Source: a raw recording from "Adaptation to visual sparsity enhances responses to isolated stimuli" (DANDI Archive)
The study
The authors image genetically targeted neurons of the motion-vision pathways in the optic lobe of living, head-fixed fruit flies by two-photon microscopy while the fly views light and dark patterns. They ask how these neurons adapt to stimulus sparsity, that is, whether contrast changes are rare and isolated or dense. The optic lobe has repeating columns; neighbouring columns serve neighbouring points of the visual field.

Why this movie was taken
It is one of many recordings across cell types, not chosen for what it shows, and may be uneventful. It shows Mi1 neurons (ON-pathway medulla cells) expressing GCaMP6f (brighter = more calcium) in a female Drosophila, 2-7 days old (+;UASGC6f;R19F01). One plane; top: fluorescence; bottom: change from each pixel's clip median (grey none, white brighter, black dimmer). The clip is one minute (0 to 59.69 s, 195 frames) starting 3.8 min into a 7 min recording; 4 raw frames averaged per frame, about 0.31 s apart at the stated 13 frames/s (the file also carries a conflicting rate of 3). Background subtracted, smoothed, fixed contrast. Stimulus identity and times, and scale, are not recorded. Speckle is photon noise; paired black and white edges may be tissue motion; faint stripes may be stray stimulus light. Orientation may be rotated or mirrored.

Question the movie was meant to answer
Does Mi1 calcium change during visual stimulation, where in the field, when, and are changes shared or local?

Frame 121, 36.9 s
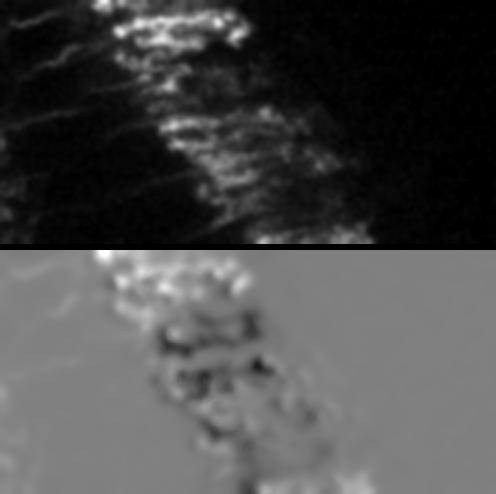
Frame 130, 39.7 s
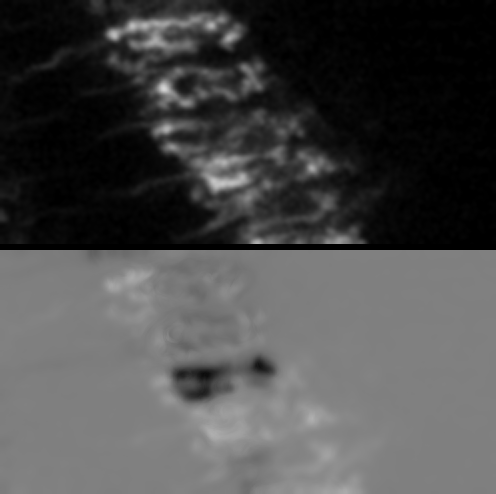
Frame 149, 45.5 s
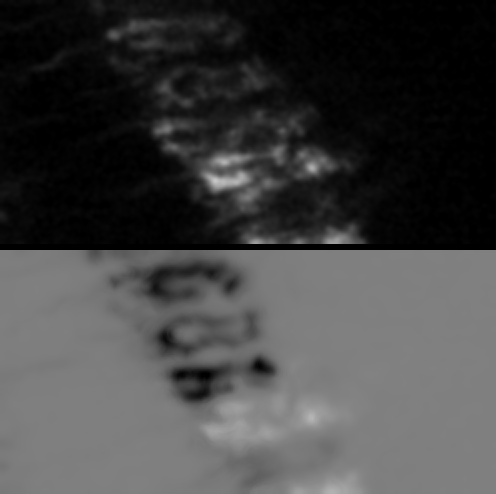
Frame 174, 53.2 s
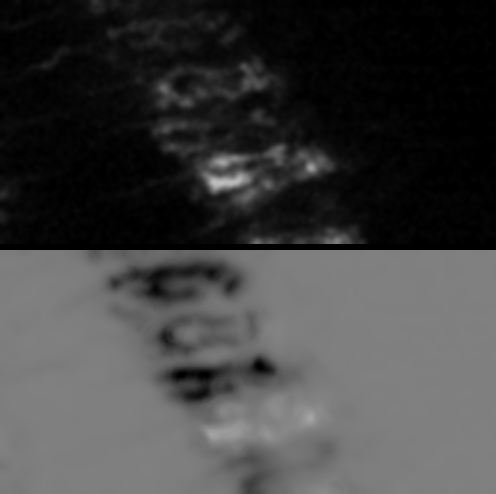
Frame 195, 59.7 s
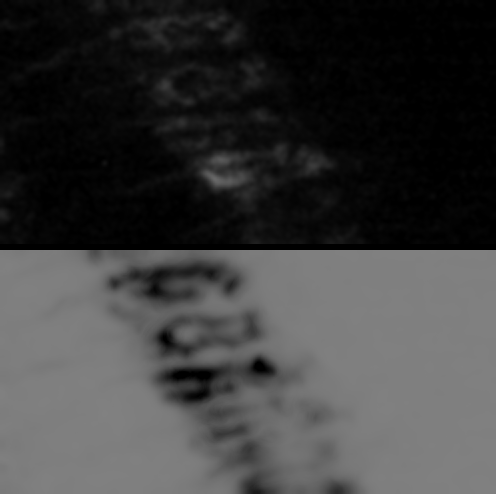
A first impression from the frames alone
Neighbouring Mi1 columns hold opposite calcium states for more than 10 s. Seen: the first three arbors lie below their clip medians while the adjacent fourth lies above, with a sharp boundary between the third and fourth, in every sampled frame from 40.9 to 56.0 s. Known: GCaMP6f decays much faster than this, and Mi1 can hold a plateau in constant light. Inference: the boundary could be a static light-dark border, lateral inhibition sharpening a weaker contrast, or columns with different adaptation histories. The fourth holds a high signal for far longer than a simple transient ON response.

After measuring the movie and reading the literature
One fly visual column stays bright, neighbours dim
In one recording from one fly, one visual column kept its calcium signal for about 15 seconds while the column next to it stayed several-fold dimmer; the stimulus was not recorded, so the cause is untested.

The cause cannot be tested here: no stimulus record, receptive-field map, red marker or z-stack exists. The evidence is one episode in one fly. About the median, no split of 10 s or more appears in the five other movies with a metric that detects it here, though relative splits occur in two once the shared signal is divided out.

Mi1 cells repeat once per column of the fly's medulla (established knowledge), so each arbor reports roughly one point in visual space. The first reader saw three arbors below and a fourth above their clip medians for more than ten seconds. In aligned traces the third column is below and the fourth above for 15.4 s (39.4-54.5 s). The fourth and fifth also differ, for 11.4 s, so 2 of 5 neighbouring pairs pass ten seconds, or 1 of 5 with a 10% margin. The raw ratio of fourth to third column, which needs no median, goes from 0.25-0.74 before 36 s to 1.67-4.61.

The wording needs changing. The fourth column kept its earlier level (1.15 times its 22-35 s mean) while the first three fell to 0.21-0.41 of theirs. 'Opposite' comes from the clip median. The fifth column fell and the sixth stayed high for a time, so there is no single border. Columns dropped separately between 37 and 58.5 s. Shorter splits, about five seconds, also occur early in the clip.

Sideways motion is not the cause. The tissue shifts about 2.5 pixels in the window, but seven earlier frames with the same shift have ratios of 0.29-0.62, and the second and third columns fell before the shift came. The first, second and fourth arbors keep their shape. The third loses its pattern, so a local depth change there is not fully excluded. Averaging four raw frames could not make a fifteen-second change.

The best explanation, inferred, is that different columns looked at different brightness. Columns fall and recover separately within a few frames, and fast fluctuations are shared by near and not by far columns. The nearest paper I opened reports a sustained Mi1 plateau in full-field light (PMC13211874); another classes Mi1 as transient. Lateral inhibition is not needed, and the third and fourth columns show no fast anticorrelation. The late fade of all six columns is slow, and dimming, adaptation and change of state remain inseparable.

The source abstract does not mention this, and the full paper could not be found. What is left is a clear single example of local Mi1 signalling; circuit-held memory is possible but unlikely.

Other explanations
1. Column-specific adaptation or slow run-down after a stimulus switch or end. For: staggered switch-off (36.9 to 58.5 s), general slow fade, smaller fluctuations in C4 (0.163 to 0.073). Against: C2, C4 and C5 rise at about 38-40 s, which suggests fresh drive. About 0.22.

2. Lateral inhibition sharpening a weaker contrast. Untestable here: needs stimulus and receptive fields. The edge is as sharp as arbor separation, and neighbours C3 and C4 are not anticorrelated in fast fluctuations (r 0.30 and 0.42), which gives no support. About 0.08.

3. Depth, tilt or in-plane motion. In-plane motion is tested and rejected: 7 shift-matched earlier frames have ratio 0.29-0.62, and the fall of C2 and C3 precedes the shift. Depth change remains possible for C3, whose pattern is lost (r 0.37-0.45), but C1, C2 and C4 keep theirs. About 0.08; a red marker or z-stack is missing.

4. Processing. Averaging 4 raw frames (0.31 s) and the clip excerpt cannot create a 15 s split in raw ratio. The excerpt does set the median, and so creates the word 'opposite'. Smoothing and one plane can mix adjacent arbors, which would blur the split. About 0.02. If the conflicting 3 Hz rate were true, durations would be longer, though 5574 frames in 7 min fits 13 Hz.

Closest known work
Nearest: PMC13211874 (opened, passages). Same cell and indicator; Mi1 gives a transient then a sustained plateau to full-field light and returns to baseline at light off. Left as new: only that individual adjacent columns in one clip diverge for 15 s under an unknown stimulus.
PMC8967382 (opened, passages): L1 and L3 carry sustained luminance signals over 10 s flashes; L3 contacts Mi1. Differs: lamina cells, full-field.
PMC12672718 (opened, passages): model with replotted data, groups Mi1 with transient cells; bears against a long plateau.
PMC6079023 (opened, passages): activating L1 for 1-8 s lowers Mi1 calcium; ex vivo and pooled, not per column.
PMC7485980 (opened, passages): sustained L2 flash responses; different cell.
PMC8371135 (not opened): abstract on OFF-pathway inputs.

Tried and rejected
NMF gave mixed components and was not used. Unfiltered registration suggested C4 did not move; high-pass registration showed all columns move together, so traces were redone after alignment. My first draft said the larger 0-5 s shift gave no comparable split; a recheck found a 4.6 s C4-C5 split there, so that argument was dropped and replaced by shift-matched frames. Fluctuation size as a test for a static stimulus was inconclusive: C4 0.163 to 0.073, C2 0.183 to 0.159, C3 rises 0.070 to 0.098. Searches 3, 10, 11, 15, 16, 17, 19, 26, 27 and 29 found no report of neighbouring Mi1 columns held apart this long; absence there is weak evidence.

